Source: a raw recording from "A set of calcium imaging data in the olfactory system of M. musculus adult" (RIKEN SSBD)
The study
In vivo two-photon GCaMP imaging at several stages of the adult mouse olfactory system, comparing activity during nasal airflow (natural breathing, artificial sniffing or continuous flow) and during odors at several dilutions.

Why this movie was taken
It is one trial of a series pairing benzaldehyde or valeraldehyde with periodic or continuous airflow. Here the labels indicate valeraldehyde 1:100 with continuous airflow in place of sniff pulses; the odor itself may be pulsed. The structures are thought to be mitral/tufted cell dendrites in olfactory bulb glomeruli (inferred). Both panels show the same 509 x 24 µm strip, 0.66 µm per pixel. Top: GCaMP fluorescence in gray (brighter when calcium rises), fixed contrast. Bottom: dF/F against the mean of 47-52 s, blurred by 4 µm: black no change, red +30%, yellow +80%, white +150% or more, blue -25%, cyan -50%. There are 207 frames, 0.106 s apart, each the mean of 3 scans, covering 47.0-68.8 s of a 76 s recording. Stimulus times are not recorded; onset near 54 s is inferred from other trials in the series. There is no motion or bleaching correction, and detector offset is not subtracted. The trial was not chosen for its content and may be uneventful.

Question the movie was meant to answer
Does fluorescence in the strip change around the inferred odor time under continuous airflow, and if so where, when and in which direction?

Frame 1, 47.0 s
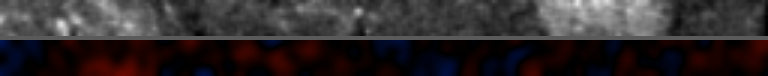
The strip probably crosses several olfactory bulb glomeruli, where axons of sensory neurons sharing one odorant receptor release glutamate onto the apical tufts of mitral and tufted cells. Depolarised tufts admit calcium through voltage-gated channels and NMDA receptors, and GCaMP reports that rise. Periglomerular and short-axon cells inhibit the terminals and tufts, so an odor can excite one glomerulus and suppress its neighbour. Sniffing normally delivers odor in pulses, and in other work airflow alone drives some sensory neurons mechanically. Continuous flow removes that rhythm, so this trial asks what valeraldehyde, an aldehyde that tends to recruit dorsal glomeruli, evokes without it.

For now the tufts show no strong activity. One compact domain, nearly 90 µm across and so glomerulus-sized, stands out with high resting fluorescence, and a coarser domain with bright spots, perhaps dendrites or small cell bodies, lies toward the far end. The difference may reflect indicator expression, dendrite density or resting calcium. The bright domain sits within about 1% of the 47-52 s baseline. The coarse domain averages about 4% above it on both of its sides, reaching about 12% beside its spots. That could be spontaneous activity, but one frame cannot establish it.

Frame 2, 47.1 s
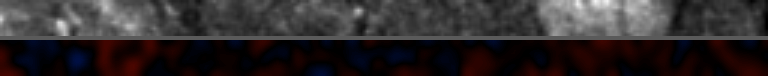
The tufts show no large calcium response in this 0.1 s step, well before the inferred odor time. Many of the small patches rearrange between the two frames, as photon noise would. The averages over whole domains are steadier, because noise in separate patches cancels.

The coarse domain as a whole eases from about 4% to about 2% above baseline, and the rise beside its spots changes shape while partly overlapping its earlier position. A small decaying transient in its tufts would look like this, though two frames are little to go on. The compact bright glomerulus is now about 2-3% above baseline, on both of its sides. A shared fluctuation in drive could do this, since its mitral and tufted cells receive common sensory input and are coupled to each other, but a change this small in a single frame could still be a focus shift.

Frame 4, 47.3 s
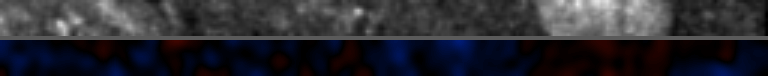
The tufts of the compact bright glomerulus keep a faint elevation, about 4% at 47.2 s and 2% here, seen on both of its sides. It has now lasted about 0.2 s and is larger than noise in a glomerulus-wide average, so a small shared calcium fluctuation in its mitral and tufted cells is possible.

All the other domains fall by about 2-5 percentage points in the same 0.1 s step, and the dim stretch beside that glomerulus ends lowest relative to where it began the recording, about 3% below baseline. Lateral inhibition could in principle pair a raised glomerulus with a lowered surround. However, the bright glomerulus loses about 2 points in the same step, and a change shared by every domain at once is more simply a slight focus shift or a change in background signal, which weighs most on dim tissue. The rise beside the coarse domain's spots is mostly gone, which would fit a brief transient as well as noise.

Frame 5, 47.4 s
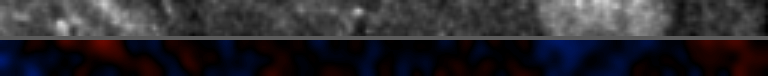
The tufts of the compact bright glomerulus lose their faint elevation as a unit and now sit about 3% below baseline, somewhat more on the side facing the dim stretch. That stretch meanwhile recovers from its dip to baseline, and the dim domain beyond the glomerulus rises to about 3% above it. The glomerulus therefore falls by about 5 percentage points in 0.1 s while its neighbours on both sides rise.

Opposite changes on the two sides of a sharp glomerular border do not suit one focus shift, and the tissue keeps its lateral position to within about 0.1 µm. A brief dip in the spontaneous drive to this glomerulus's mitral and tufted cells is the more likely reading, and a fall of a few percent is within reach of a fast GCaMP. Inhibition by periglomerular cells could shape it, but nothing here reports that. Movement in depth cannot be measured and may add a little. Glomerulus-wide swings of this size set the level a real odor response must exceed.

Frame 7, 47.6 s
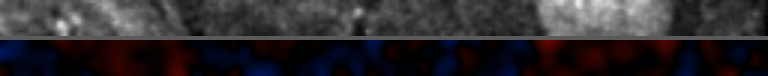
The tufts of the compact bright glomerulus swing from about 4% below baseline to 3% above it, on both of their sides. They stayed low through 47.5 s and then rose within one 0.1 s step. GCaMP can brighten that fast when a burst of input admits calcium, so a small shared depolarisation of this glomerulus's mitral and tufted cells is plausible.

The other domains do not follow it: the dim domain beyond the glomerulus falls from about 4% to near baseline, the dim stretch on its other side slips by about 1 point, and the coarse domain gains about 2. The strands and the glomerulus's border keep their sharpness and place, so tissue moving through the focal plane is a poor explanation for a change this well confined. Up, down and up again within half a second is too short a record to call a rhythm. No sustained or large calcium response has appeared in the mitral and tufted cells.

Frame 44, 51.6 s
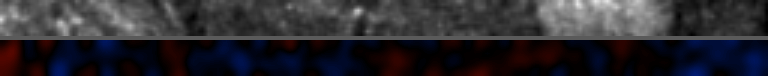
The mitral and tufted cell tufts show only small ongoing fluctuations over these 4 s, but each glomerulus fluctuates on its own. The two sides of the compact bright glomerulus rise and fall together, as do those of the coarse domain and of each dim stretch, while tissue just across a border follows a different course. The dim central stretch therefore behaves as a glomerulus too. The swings are a few percent and mostly last 0.1-0.2 s. The largest is a dip of the whole coarse domain to about 8% below baseline near 50.7 s. The bright glomerulus then dips to about 5% below from 51.0 to 51.3 s and returns to baseline here, while the far edge of the strip, which bordered a dip of its own, is raised about 5%.

Private, sharply bounded changes suit spontaneous activity shared by the cells of one glomerulus better than focus, background or photon noise. In rat, such activity is largely intrinsic or centrifugal rather than driven by sensory axons [PMC3166066]. There is no clear rhythm. Because the baseline includes these frames, steady airflow-driven activity would be hidden.

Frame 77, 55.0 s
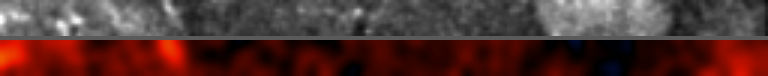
The tufts now respond glomerulus by glomerulus, in sequence. At 54.5 s a dim domain about 100 µm across, bordering the coarse domain, rises by about 22% as a unit, locally more. The compact bright glomerulus follows at 54.6-54.7 s with about 27%. The far edge beyond the coarse domain (about 60% on average, 80% at its brightest spot), the coarse domain itself (about 28%) and the dim domain beyond the bright glomerulus (about 35%) peak at 54.8 s, when the dim central glomerulus also rises by just over 10%. By 55.0 s the first two are near baseline, and the others are fading. An oblique strand bordering the coarse domain is only now reaching its peak.

Sharp borders and staggered onsets fit calcium entry, and the rises are several times larger than the glomerulus-wide swings before them. Odor reaching receptors of differing affinity probably excites each glomerulus at its own latency, although stimulus timing is unrecorded and a mechanical response to airflow remains possible. Periglomerular inhibition may shorten the bursts: the first domain loses most of its signal within about 0.2 s, so the indicator itself can follow fast changes.

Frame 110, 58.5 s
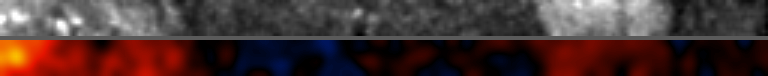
The mitral and tufted cell tufts burst rhythmically, each glomerulus at its own phase of a cycle lasting about 0.6 s. The compact bright glomerulus fires six more bursts in this interval, each 24-30% above baseline, and dips about 5% below between the later ones. It peaks at 58.3 s and is subsiding now. In every cycle the dim domain beside the coarse domain peaks 0.1-0.2 s before it, and the far edge (about 50%, locally over 70%) and the coarse domain peak about 0.1 s after it. The order at 54.5-54.9 s was therefore the first cycle of this rhythm. The dim domain beyond the bright glomerulus keeps time but fades, from about 35% to 8%. The oblique strand bordering the coarse domain behaves differently, staying raised between bursts while slowly declining.

Pulsed odor probably paces the sensory axons; mitral and tufted calcium follows odor fluctuations in other work [PMC8127944]. External tufted cell bursting and periglomerular inhibition may shape each phase. The fading suggests adaptation or growing inhibition. Fixed phases and sharp borders argue against movement.

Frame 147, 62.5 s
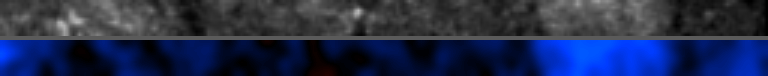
The mitral and tufted cell tufts finish their bursts and fall below their pre-odor level. The compact bright glomerulus fires three more, weaker bursts (about 25%, 20% and 19%), the last at 60.1 s, then drops within a second to about 29% below baseline at 61.1 s. By 62.3-62.5 s it is about 22-24% below, still as a sharply bounded unit. The far edge, the coarse domain and the domain beyond the glomerulus fall about 15% or slightly more. The dim domain that leads each cycle dips about 8% during the last burst and recovers, and the central glomerulus stays within about 5% of baseline.

A fall this deep suggests that ongoing activity had kept calcium up during 47-52 s, so calling those tufts "at rest" was probably wrong. In rats, continuous airflow is reported to give mitral cells steady firing [PMC3027679]. Adapted sensory neurons or inhibition by periglomerular cells could cut it. An end to the airflow is possible too, but the same glomerulus falls after valeraldehyde in a periodic-flow trial whose air rhythm continues. The sharp border and stable central spot argue against a large focus shift, and bleaching cannot fall so abruptly.

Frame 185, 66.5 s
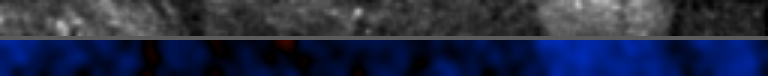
The mitral and tufted cell tufts remain without bursts, but the compact bright glomerulus regains part of its lost calcium signal. Its tufts climb from roughly 22-24% below baseline to about 14% below by 65.8-66.5 s, quickly at first and then ever more slowly. The far edge of the strip, which had burst most strongly, recovers slightly, from about 13% to 10% below, while the domain beyond the glomerulus changes little, staying near 12%.

Recovery cannot come from bleaching, so at least part of the deep dip was reversible. Inhibition by periglomerular cells, or adaptation of sensory axons after the response, may be wearing off; a return of airflow-driven input or a slow focus drift could also contribute. The residual deficit is shared by several domains, so a slow common change could explain part of it, although the central and first-responding dim glomeruli are lowered much less. The coarse domain has resumed swinging as a unit, from near baseline at 65.4 s to 10-14% below at 65.8-66.3 s and partly back, as it did before the odor. Such swings probably reflect spontaneous activity in its own tufts.

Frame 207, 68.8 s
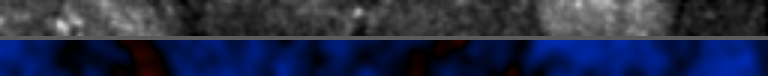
The mitral and tufted cell tufts end the recording without bursts, and their recovery has nearly stalled. The compact bright glomerulus still sits about 13% below baseline through 68.2-68.8 s, and the far edge and the domain beyond the glomerulus remain 11-13% below. The dim domain that responded first at 54.5 s has drifted down to join them, at about 7-9% below, while the glomerulus between it and the bright one stays within a few percent of baseline.

A slow deficit shared by strong, weak and early responders suits drift or some bleaching, or slow adaptation or lost airflow-driven input. Bleaching alone fits poorly for the bright glomerulus, which held steady from 47 to 54 s; the domain beyond it was already falling slowly then, so drift may explain more of its deficit. The coarse domain's inner side stays faintly raised for at least 0.6 s, but as a narrow band along its oblique strands, which suggests a small tissue shift.

Overall, the bursts after the inferred odor time and the reversible deep dip remain the best evidence of neural change; without stimulus times, neither can be tied firmly to valeraldehyde.

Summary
Sensory axons sharing one odorant receptor drive the mitral and tufted cell dendrites of one glomerulus, periglomerular cells restrain them, and GCaMP reports the calcium entering those dendrites. From 47 to 54 s each probable glomerulus fluctuated by a few percent on its own, its two sides together and its neighbours independently, which suggests spontaneous activity. At 54.5-54.6 s a dim domain, then the compact bright glomerulus, rose as units. The far edge, the coarse domain and the domain beyond the bright glomerulus peaked by 54.9 s.

The bright glomerulus fired ten bursts, the last at 60.1 s, one about every 0.61 s. It returned near or slightly below baseline between bursts, and its peaks weakened from 28-30% to about 19%. From about 60.5 s it fell below baseline, deepest near -29% at 61.1 s. It recovered to about 13% below, then nearly stalled through 68.8 s. Lost ongoing drive or inhibition probably caused the reversible part; slow adaptation or drift may explain the remainder.

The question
The movie answers this partly. Fluorescence clearly changes near the inferred odor time. The bright glomerulus bursts by about 19-30% from 54.6 to 60.1 s, and the far edge by about 40-60% (about 80% at its brightest spot) in each of ten cycles. The dim domain beside the coarse domain rises about 22% at 54.5 s and less in later cycles. The domain beyond the bright glomerulus peaks at 35% near 54.8 s and fades to about 3%. The central glomerulus changes least, by 13% at most. A decrease follows, strongest in the bright glomerulus; the first-responding dim glomerulus and the central one fall only slightly at first. In the benzaldehyde trials opened, the bursts have the same timing but the pattern across glomeruli differs: the central glomerulus, weak here, responds strongly. Odor identity therefore matters. Without stimulus times or an odorless control, part of the response could still come from airflow changes.

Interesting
1. The bright glomerulus bursts about 1.65 times per second, starting and stopping abruptly, with no comparable rhythm before or after. The bursts fall at nearly the same times in a repeat trial. Free-running bursts of external tufted cells would not align this way, so an external pulse, probably of odor, paces them. I am sure of the rhythm, fairly sure it is imposed, unsure whether odor or pressure carries it. Record valve, airflow and breathing signals, vary pulse rate and include an air-only trial.

2. The calcium signal falls far below baseline within a second of the last burst, then partly recovers. The drop follows valeraldehyde in all three trials examined, including one whose periodic airflow continues; after benzaldehyde it is absent in two and weaker in a third. Ongoing activity, perhaps airflow-driven, may have been removed or inhibited. I am confident in the dip and fairly confident in a neural cause. Stop odor and airflow separately, block GABA receptors locally, and image sensory terminals.

3. Neighbouring glomeruli keep a fixed order through all ten cycles: the dim domain leads the bright glomerulus by 0.1-0.2 s, and the far edge and coarse domain follow it by about 0.1 s. A repeat trial shows the same order. In a periodic-airflow valeraldehyde trial, apparently of the same strip, the leading glomerulus follows each air pulse before the odor and is then suppressed instead of excited. Receptor affinity, mechanical drive or lateral inhibition could explain this. I am confident in the order, moderately in the airflow contrast. Average cycles over repeated trials and dilutions with motion correction.

